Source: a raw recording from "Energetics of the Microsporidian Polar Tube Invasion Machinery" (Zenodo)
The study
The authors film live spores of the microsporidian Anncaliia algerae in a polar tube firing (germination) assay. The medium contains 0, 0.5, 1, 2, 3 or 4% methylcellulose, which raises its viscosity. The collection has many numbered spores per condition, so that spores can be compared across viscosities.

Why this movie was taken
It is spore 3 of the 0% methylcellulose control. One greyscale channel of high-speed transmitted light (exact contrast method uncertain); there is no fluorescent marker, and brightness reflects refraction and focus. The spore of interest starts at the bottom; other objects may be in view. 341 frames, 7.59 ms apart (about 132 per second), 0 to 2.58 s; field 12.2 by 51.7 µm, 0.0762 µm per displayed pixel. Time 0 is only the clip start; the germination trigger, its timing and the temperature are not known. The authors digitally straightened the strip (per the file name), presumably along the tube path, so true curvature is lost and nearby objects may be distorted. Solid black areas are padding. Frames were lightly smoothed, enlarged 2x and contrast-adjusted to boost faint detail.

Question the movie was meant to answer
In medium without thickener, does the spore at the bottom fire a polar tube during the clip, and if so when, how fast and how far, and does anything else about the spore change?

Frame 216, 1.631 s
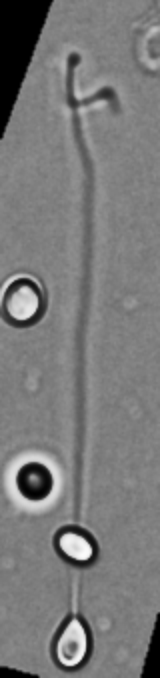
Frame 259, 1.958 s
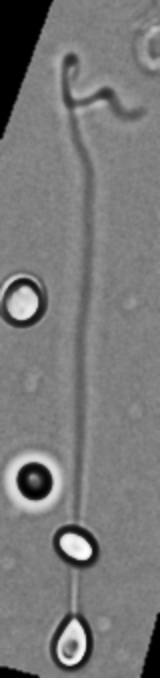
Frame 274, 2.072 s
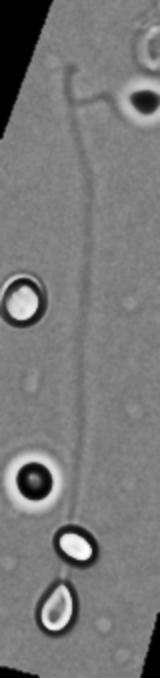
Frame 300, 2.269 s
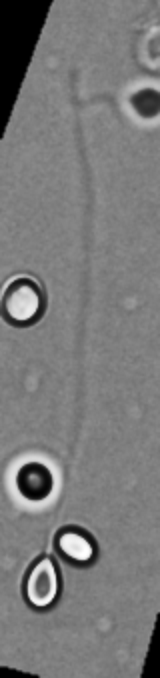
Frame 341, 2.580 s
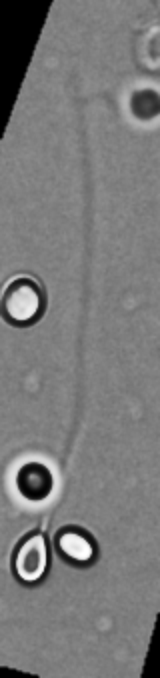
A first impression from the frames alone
The emptied spore is reeled in about 7 µm along its own tube, in jerks that do not die away. Seen: the spore keeps its place throughout eversion. It jerks forward about 0.15 µm by 1.981 s, just before cargo is visible, then travels about 7 µm apex-first by 2.580 s. After a fast start (about 40 µm/s) the mean stays near 6-7 µm/s, with near-stops at about 2.17-2.20 and 2.375-2.512 s followed by slips. The later pause comes while its coat lies against the immobile oval. Known: tubes of some microsporidia shorten after cargo release. Inference: stored tension or active shortening works against contact friction, since a freely relaxing elastic tube in water should slow smoothly. The start before visible cargo suggests that falling pressure or cargo reaching the tip, not completed delivery, triggers it. Two other spores in this medium reportedly moved 0.2 µm or less.

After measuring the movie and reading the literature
Emptied spore is dragged along its polar tube
In one of four filmed microsporidian spores seen to deliver their contents, the emptying shell was dragged about 7 micrometres along its own harpoon-like tube, first in one fast lunge and then in small slips and pauses.

What is not shown comes first: neither the force, the adhesion nor the length of the whole emptied tube was measured, so the mechanism is inferred, and the long ride rests on one spore of four seen to release cargo.

What is seen is clear. The spore stays put while its tube everts, then moves 7.2 µm by the last frame, while two still objects move at most 0.011 µm and the neighbouring oval 0.024 µm. A slow creep and a 0.12 µm step at frame 262 precede a lunge of 3.8 µm in about 75 ms, faster than first reported. Afterwards it averages 6.7 µm/s in creep, near-stops and four slips of 0.5, 0.5, 0.2 and 0.5 µm.

The timing points to the emptying tube. Cargo is visible at the tip at frame 264, and the fast motion coincides with droplet growth and fading of the shaft. The droplet end hardly moves along the strip, and the shaft was already straight in projection to about 0.1 µm over 28.6 µm. Hidden slack out of plane is not excluded.

Among the three other releases, two show a pull. Spore 14 is tugged 0.17 µm. A 4% spore reaches 0.51 µm as its clip ends, though in that crowded field neighbours also shift by about 0.1 µm. Spore 10 moves only 0.03 µm while its distal hook is drawn up. Variable sticking to the glass, onto which spores are dried, would explain the difference but is untested.

Friction can explain the jerks. At the second pause the gap to the oval is near its minimum; at the first it is 0.5-0.6 µm wider, so collision alone is insufficient, though the tube may snag. Four slips cannot show undiminished force. The proposed early trigger fares badly: the first step leads visible cargo by 15 ms here, but the pull follows cargo in both other pulled spores.

The source paper's searched passages do not mention spore motion. The nearest paper opened, PMC7526891, reports post-release shortening, a mean 3% in A. algerae and 24% in E. hellem, whose segments contract at different times. The 1992 study credited with A. algerae shortening could not be opened. What remains new is a sub-second record of one spore being dragged, a single vivid case of a process already known.

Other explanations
1. Jerks caused only by collision with the oval (about 0.2 as sole cause). For: second pause at near-minimum gap. Against: first pause about 0.5-0.6 µm wider. The tube snagging on oval or ball is not excluded. Isolated dragged spores would test it; none was found in 3 other releases.

2. Segmental or active contraction producing the jerks (about 0.1). For: E. hellem tube segments reportedly contract at slightly different times; slips do not visibly weaken. Against: no local contraction resolved; four slips only.

3. Tube sliding back into the coat (about 0.1). Not resolved here; described as not the mechanism in E. hellem.

4. Out-of-plane tilting or hidden helical slack giving apparent shortening (about 0.1). The film is a projection. Against: spore outline and neighbours stay in similar focus, and fading also occurs where the spore stays put.

5. Flow or stage drift (less than 0.01). Controls still to 0.024 µm.

6. Trigger by falling pressure or cargo arrival before exit. First step leads visible cargo in 1 of 3 releases with a measurable pull; the pull follows it in 2 of 3. Early cargo could be out of focus; pressure was not measured.

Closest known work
Nearest: PMC7526891 (opened, passages), same species and similar assay. Tubes shorten after cargo ejection, 24% in E. hellem and 3% in A. algerae at 3 s; E. hellem segments contract at slightly different times. Same: shortening at release. Left as new: a spore dragged about 7 µm with sub-second slips (1 of 4 releases). Its start-to-hook span is roughly 40 µm, so the drag would exceed the 3% mean if it is all shortening, which was not measured.

Frixione et al. 1992 (its ref 24, credited with A. algerae shortening): not openable; it may describe spore movement.

PMC10931468 (opened, passages): V. necatrix tube shortens after cargo emergence; wall proposed to stretch and contract. No dragging in those passages.

PMC10468886 (opened, passages): review repeating rapid shortening after release.

PMC10381864 (opened, passages): PTP1 elasticity only.

PMC10865828 (opened): no match.

PMC10942582 (opened, passages): source.

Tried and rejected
- Drift and duplicated frames: rejected.
- Display or sampling: even frame spacing is assumed. A dropped frame could inflate the single-frame 107 µm/s peak, but not the multi-frame slips and pauses. The strip is described as straightened; still controls exclude a time-varying warp, but local distances may be distorted. The other-movie pulls come from clips labelled as plain crops. Each frame was measured alone; averaging was used only for tube traces.
- Slack in the traced shaft as the source of 7 µm: rejected in projection only.
- Kink tracking to locate contraction: unreliable.
- Smooth exponential relaxation after the lunge: poor fit.
- Cargo arrival before exit as a general trigger: order not repeated in spore 14 or 4% spore 5.
- First drift run failed on a library argument, redone in a check.
- Literature searches found no report of a spore dragged in jerks; a check did not find the 1992 paper.
- Not possible here: adhesion test, isolated dragged spore, full tube length, out-of-plane shape.

